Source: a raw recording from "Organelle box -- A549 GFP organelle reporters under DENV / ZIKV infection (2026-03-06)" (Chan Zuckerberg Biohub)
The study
Live human A549 lung adenocarcinoma cells, each well carrying one of six GFP-tagged organelle markers, were imaged in 3D every 6 h on a spinning-disk confocal, with dengue virus, with Zika virus, or uninfected (two replicate wells). The collection allows organelles to be compared across these conditions.

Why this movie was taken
It is one of 9 dengue fields with the PEX3 marker, all from well C6; fields of one well may overlap and are not independent replicates. Nobody chose it for what it shows. Left panel: GFP-tagged PEX3, marking peroxisomes, as a maximum projection that may not span the cells' whole depth, shown with gamma 0.7; the brightest parts can saturate. Right panel: label-free phase of the same field, one plane. 0.353 µm per pixel. Four frames, at 0, 6, 12 and 18 h after the first frame; filming began a few hours after virus was added, and the dose is not given. No channel reports which cells are infected. Cells can move, divide or detach unseen between frames. Bleaching, drift and focus are not corrected.

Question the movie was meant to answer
Do the amount, brightness or distribution of the peroxisome marker, or the shape and number of the cells, change over 18 h in a dengue-exposed well, and do any changes differ from those in uninfected wells?

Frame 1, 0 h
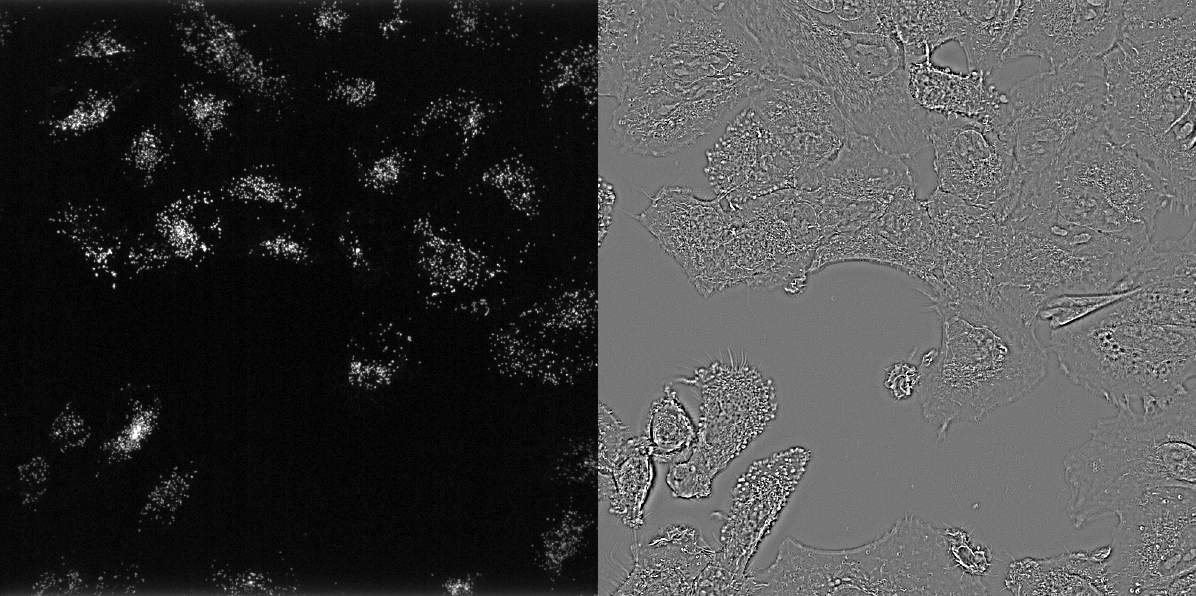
These A549 cells, an epithelial-like lung carcinoma line, carry GFP-tagged PEX3, a peroxisomal membrane protein that docks PEX19 so that newly made membrane proteins can be inserted. Peroxisomes oxidise very-long-chain fatty acids, begin ether-lipid synthesis, handle hydrogen peroxide and host some of the antiviral adaptor MAVS. Dengue replicates on remodelled ER membranes, and in other work flavivirus infection lowered peroxisome numbers. Capsid binding to PEX19 was the first explanation, with weaker interferon induction as the proposed gain, but a Zika capsid mutant that cannot bind PEX19 still reduced peroxisomes in A549 cells, so the mechanism is disputed (PMC8874546). The test here is whether the PEX3-marked population shrinks, clusters or dims, and whether cells are lost.

At this first time point, a few hours after virus addition, the peroxisomes look like an ordinary dispersed population: each cell holds many separate puncta, with little diffuse or reticular signal. Most gather near the nucleus, and in several cells where the nucleus can be seen they already lie mainly to one side of it, probably where microtubules converge; broad, flat cells spread theirs more widely. Differences in brightness and density between cells may reflect reporter expression or cell thickness as much as physiology.

Most cells are spread in a contiguous sheet with a smooth concave margin along open substrate, which takes up about a fifth of the field. Several compact, granular cells sit apart, and a small rounded, blebbed body beside the margin may be a dying cell or a fragment. None of this identifies infection, so the frame serves as a baseline.

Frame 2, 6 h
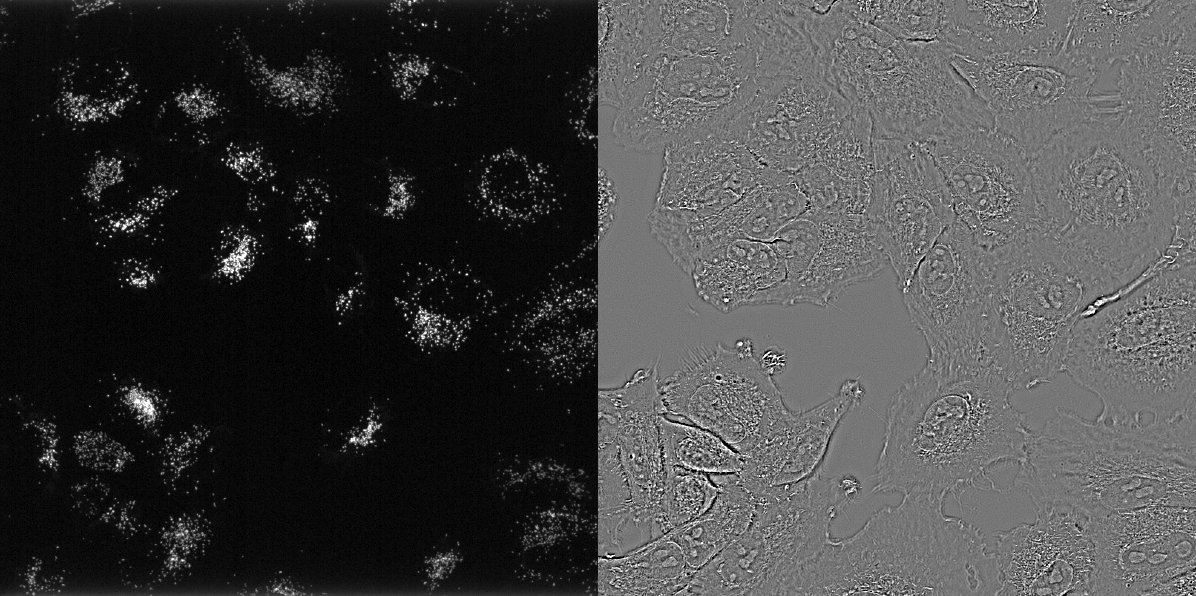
The cells are mostly moving and spreading, with no sign yet of virus-driven collapse. Open substrate has roughly halved, from about a fifth to a tenth of the field. The compact, granular cells that sat apart have mostly flattened and joined neighbours in a larger group, although two or three within it stay thick, and the gap between this group and the main sheet has narrowed. On the far side of the gap, broad flat lamellae have spread until the main sheet joins the cells below it, leaving only small holes between them. The concave margin has been reorganised, and several smaller cells now pack tightly at the sheet's edge. Division could contribute, but six-hour gaps hide it. Nuclei and nucleoli stand out more, through flattening or a different focal plane.

PEX3 still marks many discrete peroxisomes, without obvious loss or a shift to diffuse signal. In several cells they keep a denser cap on one side of the nucleus, as some did at 0 h, including the large cell bordering the gap, while another cell shows an open ring around its nucleus. The layouts probably reflect microtubule-based positioning as cells move and change shape; an early infection effect cannot be excluded from this field alone. A few small rounded bodies persist, but there is no evident wave of cell loss.

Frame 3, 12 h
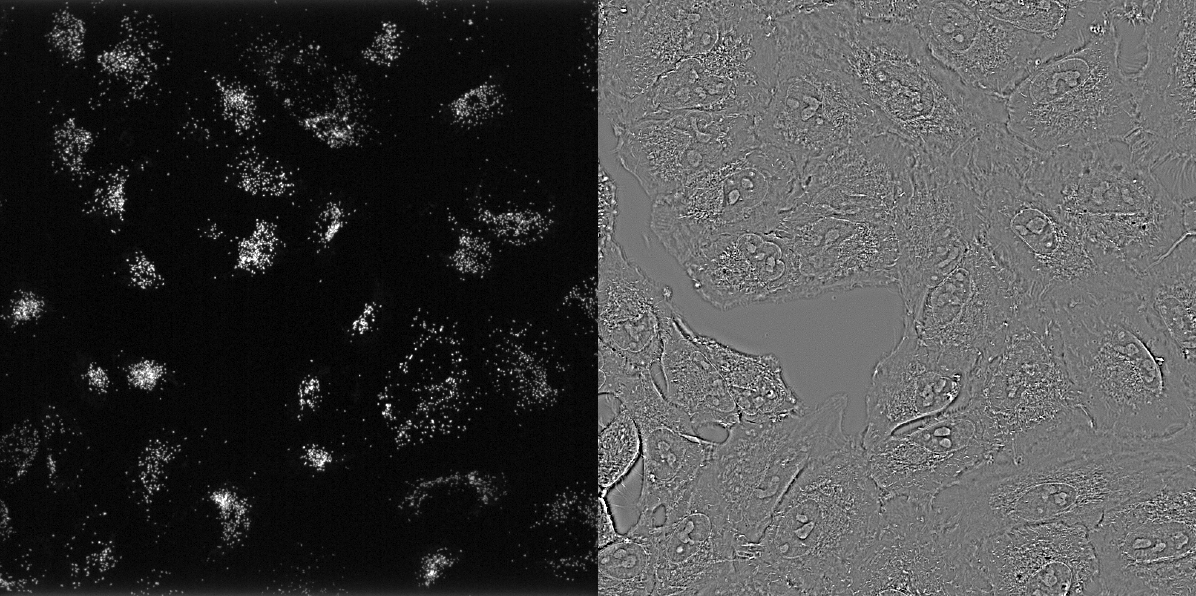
The sheet keeps closing over open substrate, now about a twentieth of the field, and the cell population is being maintained. The lower group now meets the neighbouring sheet, leaving a pocket that opens through a narrow channel along the upper sheet's margin. Where one large cell bordered the gap at 6 h, two smaller cells now lie side by side, separated by a sharp cleft, each with a compact peroxisome cluster. Division with the peroxisomes shared between daughters is plausible, although the two together carry about 1.6 times the PEX3 signal of the large cell, so either the marker grew as well or a neighbour moved in. The small rounded bodies beside the gap have largely gone, probably detached or cleared, while most cells remain flat and attached.

PEX3 still marks abundant discrete peroxisomes, without an obvious shift to diffuse signal. Their layouts change in opposite directions: the cell that probably held the open ring at 6 h now keeps its peroxisomes on one side of the nucleus, while a broad cell near the gap, probably one that was capped, spreads its peroxisomes widely and another holds them in an arc. This favours cell-by-cell repositioning over a shared collapse. Any loss confined to infected cells would be hidden here, since none can be identified.

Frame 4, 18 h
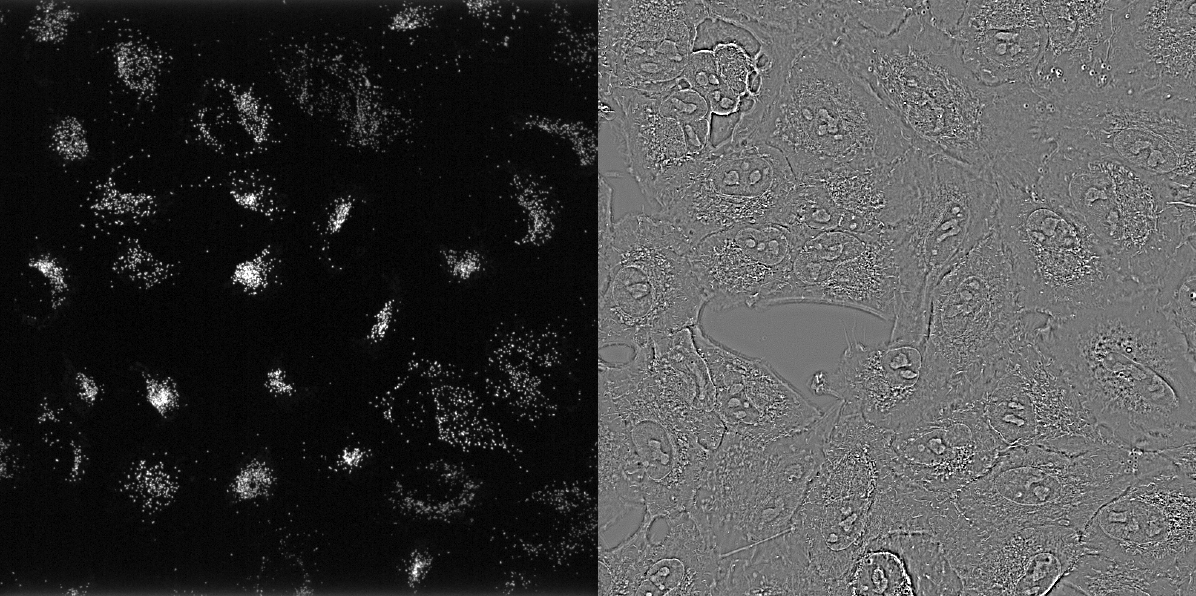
The epithelial sheet has almost sealed. Cells from both sides have met across the narrow channel, leaving one main, smooth-edged pocket about 70 µm long and a few small openings near the field's edge, as expected of motile A549 cells spreading by lamellipodia. The small body now at the pocket's edge may be shed debris. Two compact cells have sharp, phase-bright outlines, near the upper and lower margins. Both still show nucleoli, which argues against mitosis; the upper one is scalloped, with gaps around it, as if pulling back from its neighbours, so retraction or early death is more likely than division. Similar outlines near the sheet's side at 12 h are gone, flattened or out of view, so these shapes are not accumulating.

PEX3 still marks abundant separate peroxisomes, and their arrangement shifts in opposite directions. The cell above the pocket packs its peroxisomes tighter, while a cell farther below and to the side extends its arc into an uneven ring around most of the nucleus, and the broad upper cell disperses its cap. Local microtubule transport explains this better than a shared viral effect. By now infected cells probably make capsid, but no peroxisome loss stands out: the density and brightness of puncta across the covered area are within a few per cent of 0 h. Loss in a few infected cells would need infection labelling.

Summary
PEX3 sits in the peroxisomal membrane and docks PEX19, which delivers newly made membrane proteins. In mammalian cells the organelles travel along microtubules with kinesin and dynein (PMC5888202), so their layout can follow cell shape and polarity. At 0 h, discrete peroxisomes lay mostly near the nucleus, already to one side of it in several cells, while compact, granular cells sat apart from a sheet bordering open substrate. By 6 h most of those cells had flattened and joined neighbours, and the sheet had spread over half of the open area. By 12 h the groups had met, and two smaller cells, possibly daughters, occupied the place of one large cell. By 18 h one main pocket about 70 µm long remained near the field's centre. Open substrate fell from about 22% of the field to 11, 5 and 2–3%. Some cells tightened their peroxisomes while others spread them. The A549 cells therefore stayed motile and attached, covering the gap by spreading, migration and perhaps some division, while repositioning a persistent peroxisome population cell by cell. The few compact or rounded cells did not accumulate.

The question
This movie answers it partly. From 0 to 18 h, peroxisomes remain abundant and discrete. Resolved puncta rise from about 2,080 to 2,420 as cells cover more substrate, but per covered area they change by only −3%, and their typical brightness by −1%; losing a quarter of them field-wide would have been detected. Cells in view stay at roughly 33–35 by eye. Distribution does change, but in different directions in different cells. Cell shape changes most between 0 and 6 h, when compact cells flatten, and no wave of loss follows. Three uninfected fields from two wells also close their gaps, show caps and rings, and contain occasional compact, bright-edged cells. Their puncta per covered area change by −8 to +18%, against −3 to −13% in this and two other dengue fields, so no clear dengue effect emerges; a small one cannot be excluded, with all dengue fields from one well. Diffuse PEX3 appears in a few cells of one uninfected field and not here, so it would not by itself mark infection. Infected cells are unmarked, so loss restricted to them is not tested; dense clusters are undercounted, and bleaching and saturation limit the brightness comparison.

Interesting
1. Peroxisomes form a one-sided cap in some cells and a ring in others (0 to 18 h), and cells switch between the two in both directions. Uninfected cells show both patterns. Caps could mark the centrosome side of the nucleus, with dynein drawing peroxisomes inward. The patterns are clear; the cause is a guess. Test by labelling centrosomes and microtubules, imaging every few minutes, and inhibiting dynein.

2. The two possible daughters beside the gap at 12 h still hold small clusters at 18 h, with little change in PEX3 signal, yet together they carry about 1.6 times that of the large cell at 6 h. If they are daughters, marker growth accompanied the division; if not, one moved in. Confidence is low, because division was not seen. Test by tracking mitoses with a nuclear marker and counting peroxisomes in 3D.

3. Neighbouring cells differ markedly: a broad upper cell carries fine, dim puncta at 18 h, while a cell toward the lower right carries sparser, brighter ones. This could reflect reporter dose, cell thickness or ploidy, or real differences in peroxisome content. The contrast is fairly certain, its source is not. Test with endogenous PEX14 and catalase staining, DNA content and viral antigen in the same cells.

